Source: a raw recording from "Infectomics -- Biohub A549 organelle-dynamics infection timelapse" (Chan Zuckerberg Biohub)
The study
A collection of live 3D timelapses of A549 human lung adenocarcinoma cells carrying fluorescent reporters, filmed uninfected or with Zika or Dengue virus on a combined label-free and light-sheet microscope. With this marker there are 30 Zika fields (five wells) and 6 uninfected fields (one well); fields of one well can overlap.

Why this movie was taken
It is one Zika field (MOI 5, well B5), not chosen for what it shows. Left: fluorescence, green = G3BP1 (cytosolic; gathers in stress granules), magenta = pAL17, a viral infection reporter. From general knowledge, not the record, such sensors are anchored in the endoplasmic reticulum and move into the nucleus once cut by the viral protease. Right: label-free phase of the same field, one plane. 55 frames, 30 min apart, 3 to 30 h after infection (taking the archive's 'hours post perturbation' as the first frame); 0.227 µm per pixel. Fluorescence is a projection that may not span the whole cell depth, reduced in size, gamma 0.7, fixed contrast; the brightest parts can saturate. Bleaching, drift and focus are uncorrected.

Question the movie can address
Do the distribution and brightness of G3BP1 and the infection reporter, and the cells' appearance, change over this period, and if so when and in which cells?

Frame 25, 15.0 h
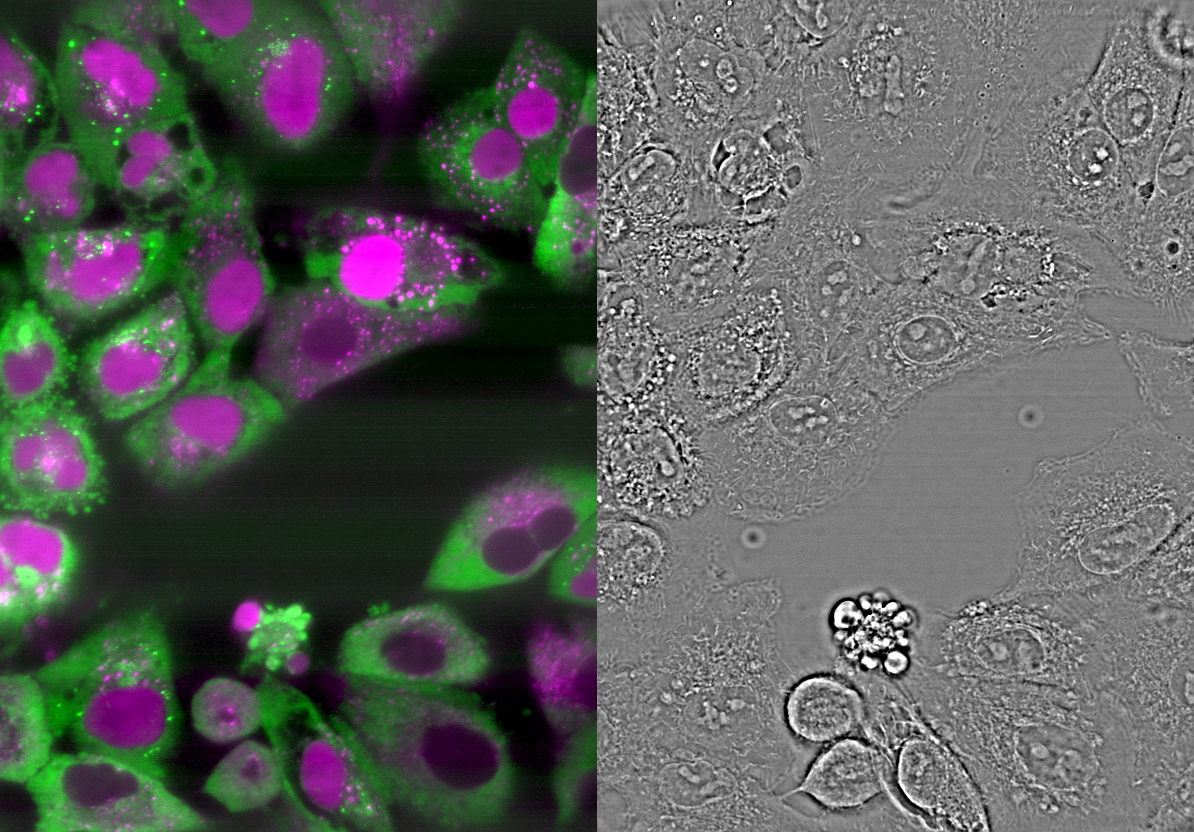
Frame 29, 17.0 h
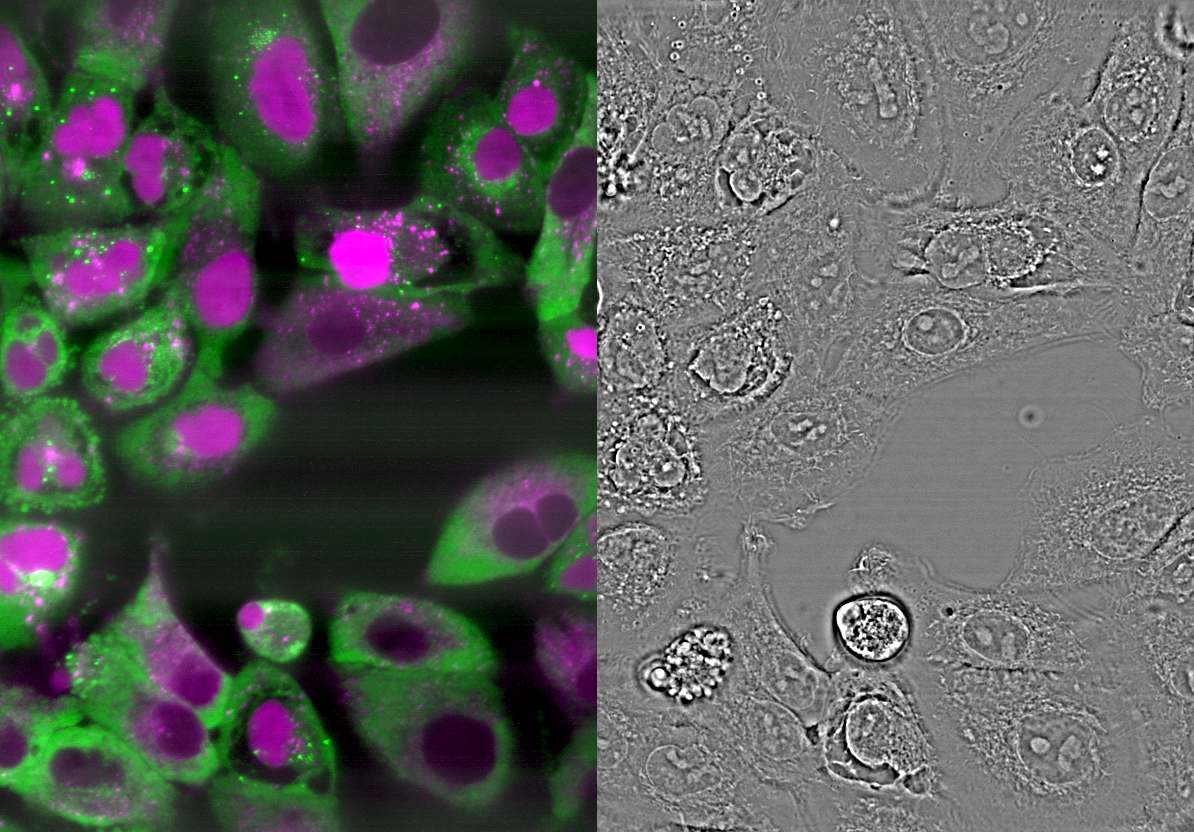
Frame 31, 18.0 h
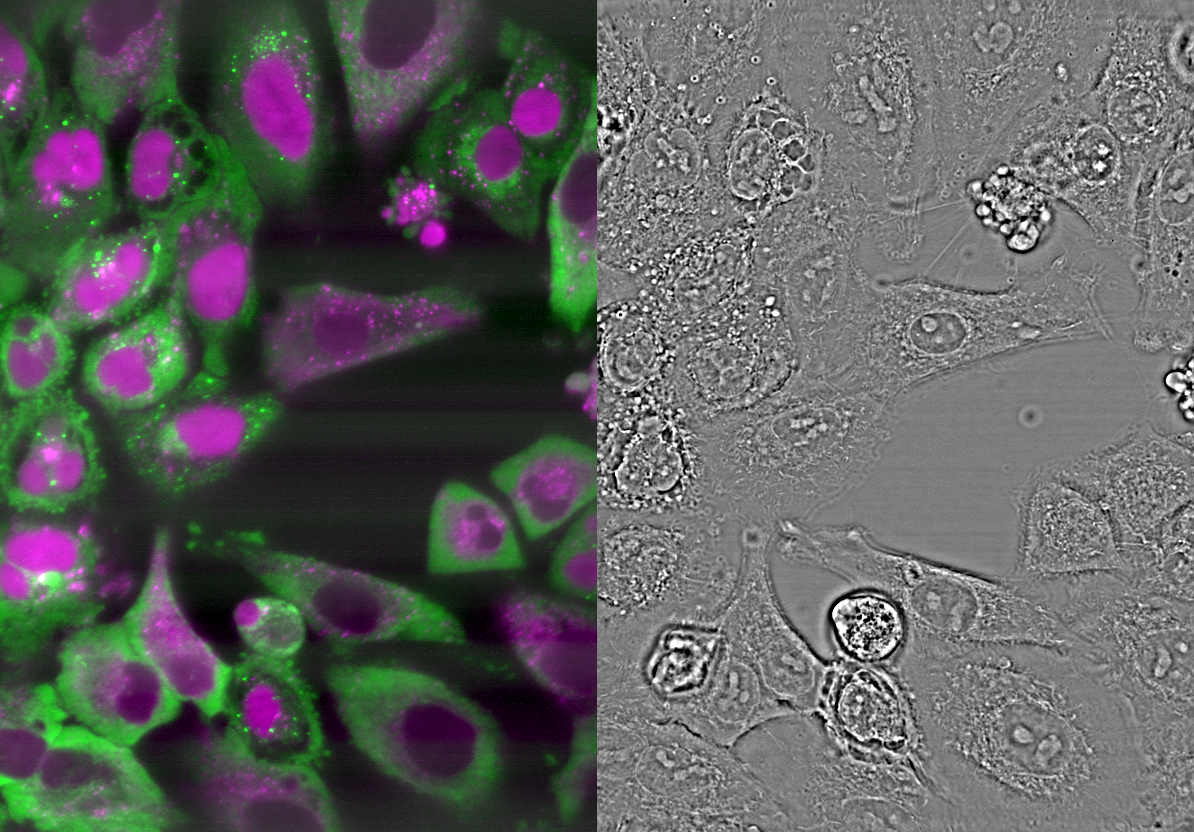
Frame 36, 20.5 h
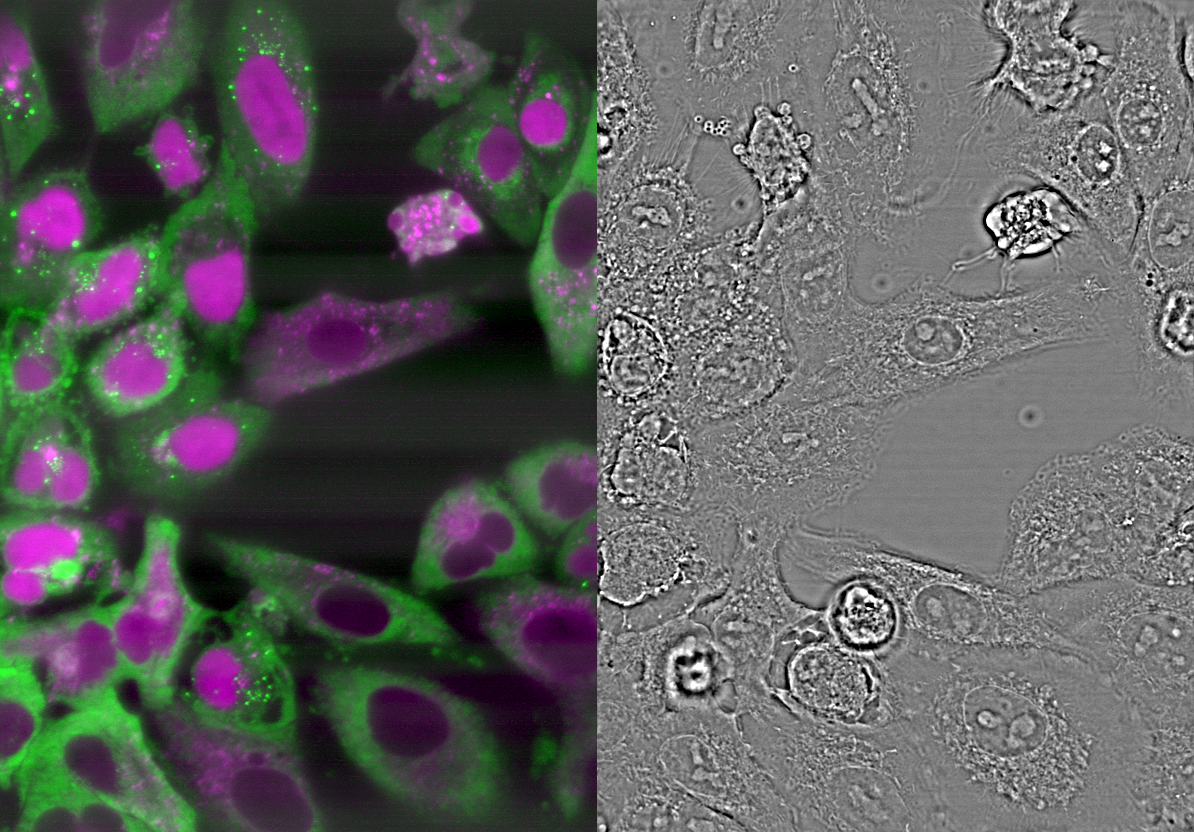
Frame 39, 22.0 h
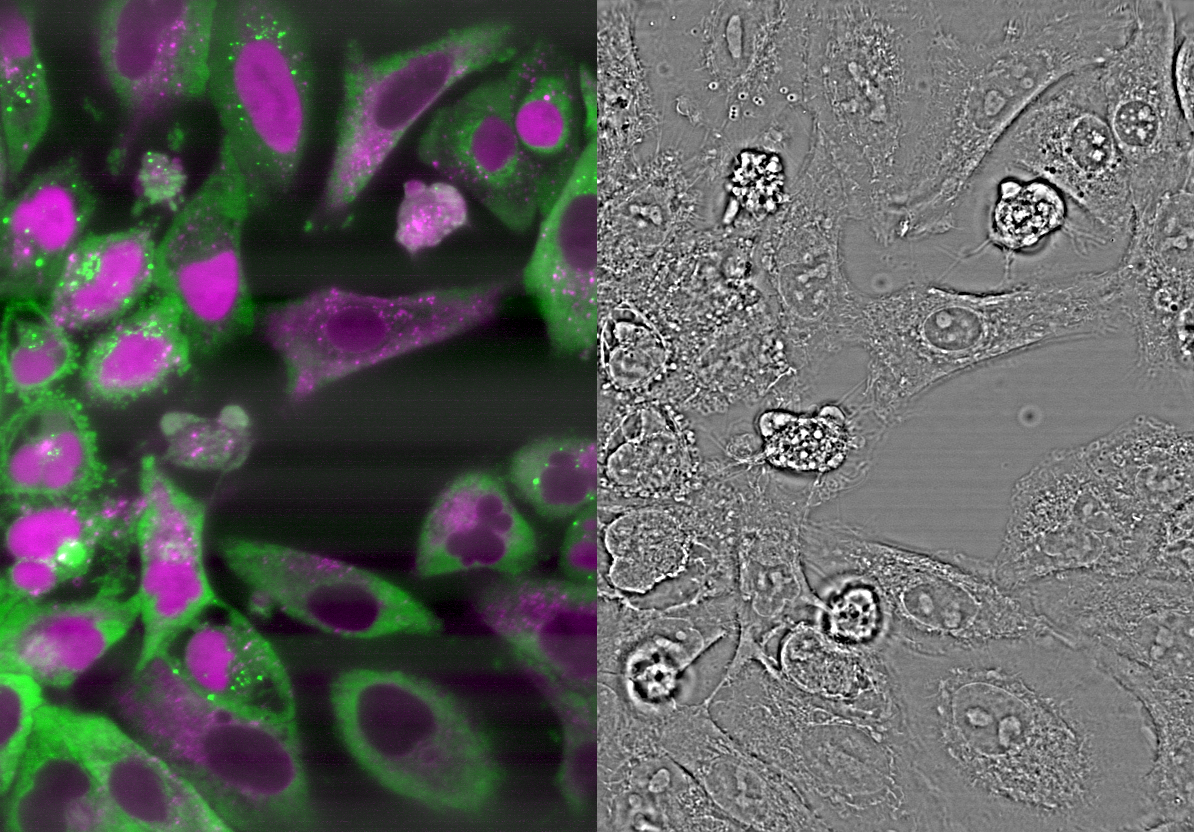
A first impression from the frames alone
One of two adjoining nuclei loses sensor and swells while the cell stays attached. Frames: both nuclei are sensor-bright at about 15 to 18 h. Later the one nearer the gap is much dimmer while its partner stays bright. Around it, phase shows a large, rounded body with coarse, net-like texture from about 22 h to the end, and G3BP1 there becomes weak. It does not bleb or collapse as other dying cells do. The notes do not describe it. Inference: a slow nuclear or perinuclear swelling with leakage of free sensor, different from the fast deaths. If both nuclei share a cytoplasm, their different sensor content would point to failure of one envelope. Two touching cells, one dying slowly, or a large vacuole over the nucleus are simpler alternatives.

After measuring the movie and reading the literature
Infected cell fades and shrinks without blebbing
In one Zika-exposed human cell, the infection reporter faded from a shrinking nucleus over about twelve hours while the cell filled with dark droplets and pulled in without blebbing, and its touching neighbour kept a bright nucleus.

This concerns one cell. The tests that would settle its mechanism (a membrane dye, an envelope marker, the 3D stack) cannot be run on these files, so what follows separates what is seen from what is inferred.

Two touching cells at the upper right follow different paths. A rounded cell at 7 h precedes two neighbouring nuclei at 8.5 h, so they are probably sisters, although division was not caught. Both nuclei gain the infection reporter equally until about 10.5 h, then diverge. The upper-right nucleus, B, reaches a plateau and loses about a quarter of it late; the lower-left, A, peaks near 13 h and declines.

A's fade is real. Its nuclear reporter falls from 0.38 to 0.11, and its ratio to the surrounding cytoplasm from 3.9 to 1, while B, about 12 µm away, stays at 4-6. Field-wide dimming is 15-20%. A few other nuclei also dim, one at the edge by half, so part of A's loss is shared, but A's is the deepest among the tracked sensor-positive nuclei.

The swelling is not real. Nucleus A roughly halves in area. The rounded body in phase is the whole of cell A, filling with dark, vacuole-like droplets and contracting without blebbing. A gap between A and B is visible from roughly 15-18 h.

From 13.5 to 22.5 h reporter declines while G3BP1 remains excluded from the nucleus. Afterwards the reporter gradient disappears, surrounding G3BP1 drops and its exclusion weakens. I infer slow degeneration with loss of nuclear retention. Several measurements limit this: cytoplasmic reporter does not rise as nuclear reporter falls; mean G3BP1 over the hand-drawn cell hardly changes, so most of its summed loss follows the contracting outline; and B's G3BP1 exclusion also weakens late. A projection through a thinning nucleus could produce part of the change. Leakage from the cell is not shown, and A is still attached when the film ends.

The full pattern was seen in 1 of 73 sensor-positive tracks over five Zika movies, and in none of the four other Zika wells. Four weaker fades were flagged there; the one inspected ended in blebbing. The control movie had no sensor-positive nuclei and cannot test it.

There is no source paper. The nearest paper opened shows Zika degrading nuclear pore proteins by 24 h (PMC7354628); loss of the nuclear barrier in dying cells (PMC7184752) and Zika-induced vacuolating death (PMC9555206) are also in print. Only the live time course in one cell is added. Its modest use is a caution: an infected cell can lose its nuclear reporter while still attached, so late counts of reporter-positive nuclei may miss some.

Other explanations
1. Reporter shutdown or degradation in a stressed, living cell (15-20%). For: gradual early fall, no cytoplasmic rise of sensor. Against: does not by itself give shrinkage and droplets.
2. Projection effect of a thinning, shrinking nucleus (about 10% as main cause, likely contributor). For: area already falls 19% by f40; would lower sensor contrast and G3BP1 exclusion together. Against: a larger contrast loss than B, which also shrinks (1770 to 1520 px) but keeps a 4-fold ratio.
3. Binucleate cell with one failed envelope (5%). For: no clear border at f12-20. Against: later gap, unequal G3BP1, only A contracts.
4. Focus, bleaching or shading alone (<5%). For: other nuclei dim. Against: B about 12 µm away; A's nuclear detail persists in phase.
5. Overlying corpse (<3%). The corpse below-left stays distinct.
6. Nuclear swelling (<3%). Against: area halves.

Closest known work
Nearest opened: PMC7354628. Zika reduces nucleoporins TPR, Nup153 and Nup98 at 24 h and distends the nuclear envelope. Same: virus, time window, a possible route to a leaky nucleus. Differs: Huh-7, fixed cells and blots; no nuclear protein followed live.
PMC7184752 (opened): review of raised nuclear-envelope permeability in dying cells, not viral.
PMC9555206 (opened): Zika-induced vacuoles and paraptosis-like death in neural progenitors; cites Monel et al. 2017 (PMC5470047, not opened) for other cells. No nuclear reporter.
PMC9640912 (opened): cleavable ER-anchored reporter enters the nucleus from about 8 h in dengue and keeps increasing; no late loss in the passages read.
What is left as new: only the live time course of reporter loss in one cell.

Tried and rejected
Swelling. One failed envelope in a shared cytoplasm (early line profiles undecided). Look-alikes: C6 ghost cell (collapses between two frames, then balloons and fades); D5 dim cell (a sensor-negative cell seen after infected cells died); B6 fade (multilobed nucleus, then blebbing). Three other flagged fades (two in B6, one in D5) were not inspected.

